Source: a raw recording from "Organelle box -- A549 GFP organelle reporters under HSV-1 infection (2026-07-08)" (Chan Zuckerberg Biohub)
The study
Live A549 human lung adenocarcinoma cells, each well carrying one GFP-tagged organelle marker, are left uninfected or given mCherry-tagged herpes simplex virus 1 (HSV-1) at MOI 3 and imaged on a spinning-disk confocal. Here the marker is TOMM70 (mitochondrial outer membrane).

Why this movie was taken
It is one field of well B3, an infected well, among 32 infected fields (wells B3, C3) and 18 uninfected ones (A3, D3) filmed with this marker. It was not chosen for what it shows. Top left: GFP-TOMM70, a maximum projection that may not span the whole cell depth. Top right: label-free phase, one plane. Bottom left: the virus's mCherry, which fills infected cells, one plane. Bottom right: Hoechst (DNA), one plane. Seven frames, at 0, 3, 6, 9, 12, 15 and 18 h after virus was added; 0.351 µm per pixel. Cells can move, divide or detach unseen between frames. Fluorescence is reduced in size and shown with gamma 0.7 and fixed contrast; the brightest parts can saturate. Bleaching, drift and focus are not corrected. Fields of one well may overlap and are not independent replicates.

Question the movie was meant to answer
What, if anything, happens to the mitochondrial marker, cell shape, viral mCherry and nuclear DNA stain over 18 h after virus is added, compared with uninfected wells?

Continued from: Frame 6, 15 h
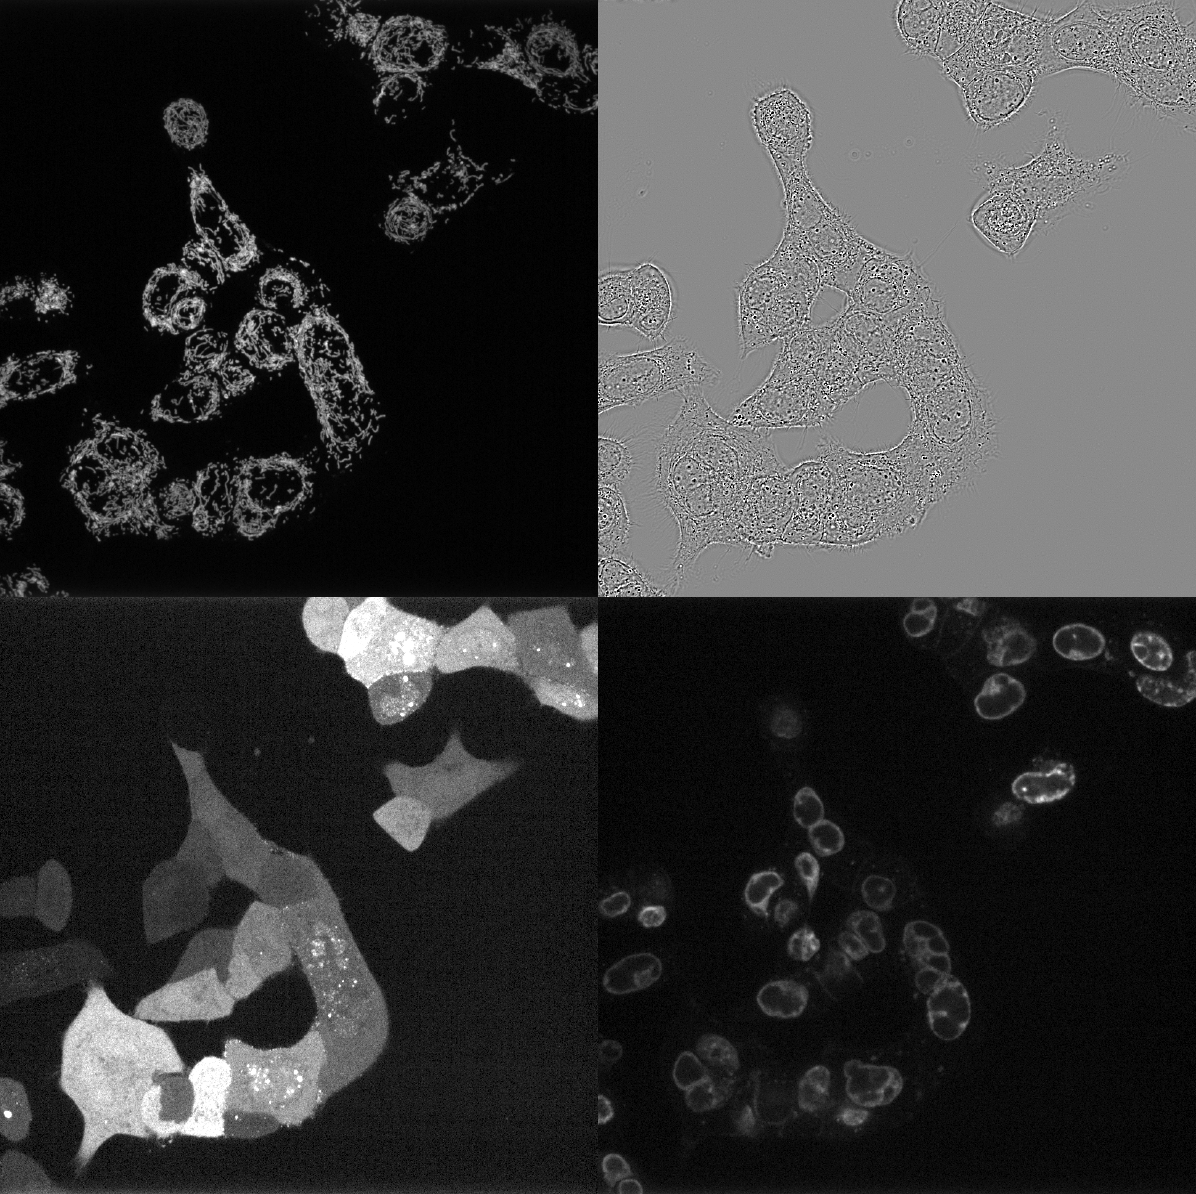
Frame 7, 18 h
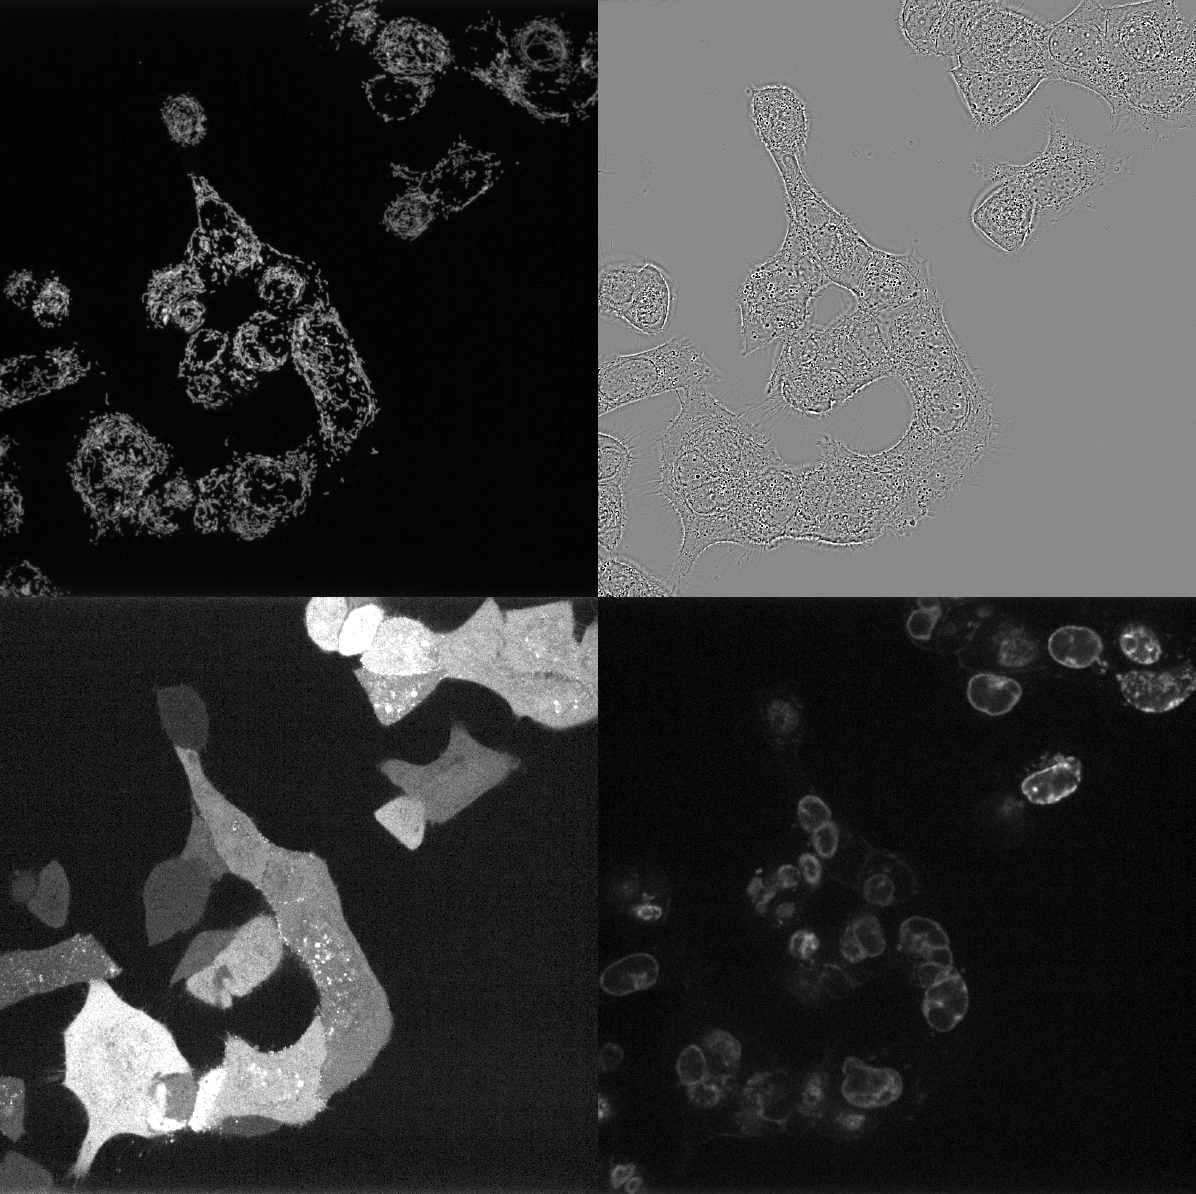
The infection has reached the tip cell, which now shows dim mCherry. Its chromatin is still uncondensed after 3 h of rounding, so early infection or weakened adhesion explains that shape better than mitosis.

In the upper cluster, a cell with little more than half its neighbours' mCherry at 15 h now matches them. Where neck meets arm, levels were already alike at 15 h, and the dimmer region between them has brightened, with only a line of puncta marking one old junction. Such equalising makes fusion more plausible again, but short stretches of border remain in the upper cluster and expression may simply converge; sharp steps elsewhere show fusion is not general.

A central wedge-shaped cell has pulled back from the lower mass, leaving taut retraction fibres and a wider gap, as actomyosin tension would do against failing adhesions. Mitochondria in the neck and lower strip look shorter and more scattered, while several central cells keep them in rings around their nuclei. One dim positive cell's curved nucleus now appears as several pieces, perhaps lobulation or death.

Most cells remain attached at 18 h. The islands have not regrown over their gaps, whereas uninfected cells filmed in parallel have spread into nearly closed sheets, so the retraction is at least partly linked to infection.

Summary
HSV-1 delivers its genome to the nucleus, expresses its genes there and can turn the cell toward making virus. At 0 and 3 h these A549 cells showed no mCherry; the islands already varied in shape and mitochondrial layout, and one cell had rounded, probably in mitosis. By 6 h two cells were dimly positive and three other sites barely so, while much of the island had narrowed and parted without detectable reporter. Expression was widespread by 9 h, including faintly in the arm, reached several central cells and dimly the neck by 12 h, strengthened in the neck by 15 h, and appeared faintly in the rounded tip cell by 18 h.

As cells became positive, many nuclei changed from textured chromatin to bright rims around dark interiors, consistent with replication compartments displacing host DNA [PMC6832731]. Long mitochondrial filaments at 6–9 h gave way in many cells to shorter pieces; rings around nuclei were common at 15 h and remained in some cells at 18 h. Cells retracted and gaps opened, yet most stayed attached.

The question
MCherry is clearest: absent at 0–3 h, faint at 6 h, widespread from 9 h and stronger by 18 h, at uneven levels; three uninfected fields stayed dark. Chromatin gains peripheral rims from 9 h. Hoechst unevenness within nuclei rises from 0.21 to about 0.31 here and in two other infected fields but stays near 0.20 in the uninfected ones. Hoechst also dims by half or more without virus, so dimming alone is not a viral effect.

Mitochondrial networks break into shorter objects: skeleton length per object falls by about 30% in the three infected fields and by 0–18% in the uninfected ones. GFP fades more in infected cells and focus varies, so part of this may be loss of visibility; perinuclear rings also occur without virus. Published work disagrees, reporting fragmentation in THP-1 cells [PMC8609356] but elongation in other infected cells [PMC9262197].

Uninfected fields fill from 82–87% to 95–98% cell cover and gain nuclei, while this field falls from 60% to 54% and the other infected ones also shrink. Retraction is therefore linked to infection at the level of the well, although it began by 6 h in cells without detectable mCherry and the infected fields started sparser.

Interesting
1. Neck and arm differ about fivefold in mCherry at 12 h but match at 15 h, and a dimmer upper-cluster cell matches its neighbours at 18 h. This could mean virus-induced fusion. Confidence is moderate to low, because expression may simply converge, some borders persist, and the isolated pair matched at 12 h then diverged. Faster imaging with a membrane dye, photobleaching across the border, or blocking the viral fusion protein gB would test it.

2. One cell to the left of the main island keeps long mitochondrial cables and textured chromatin while negative at 12 h; at 15 h mCherry is barely detectable, yet its mitochondria are short and its chromatin already forms a rim. Organelle and nuclear remodelling may run ahead of reporter level. Confidence is high for the sequence, moderate to low for the cause, since this is one cell sampled every 3 h. Imaging every few minutes with an ICP8 or ICP4 reporter would order the steps.

3. A small cell in the lower strip remains dim among bright neighbours from 9 to 18 h, changing little after 12 h. It may have received few active genomes or may restrict the virus, or may lie partly outside the single mCherry plane. Confidence is high that it differs, low on why. Counting genomes by FISH, with PML and interferon-response markers, would separate these.

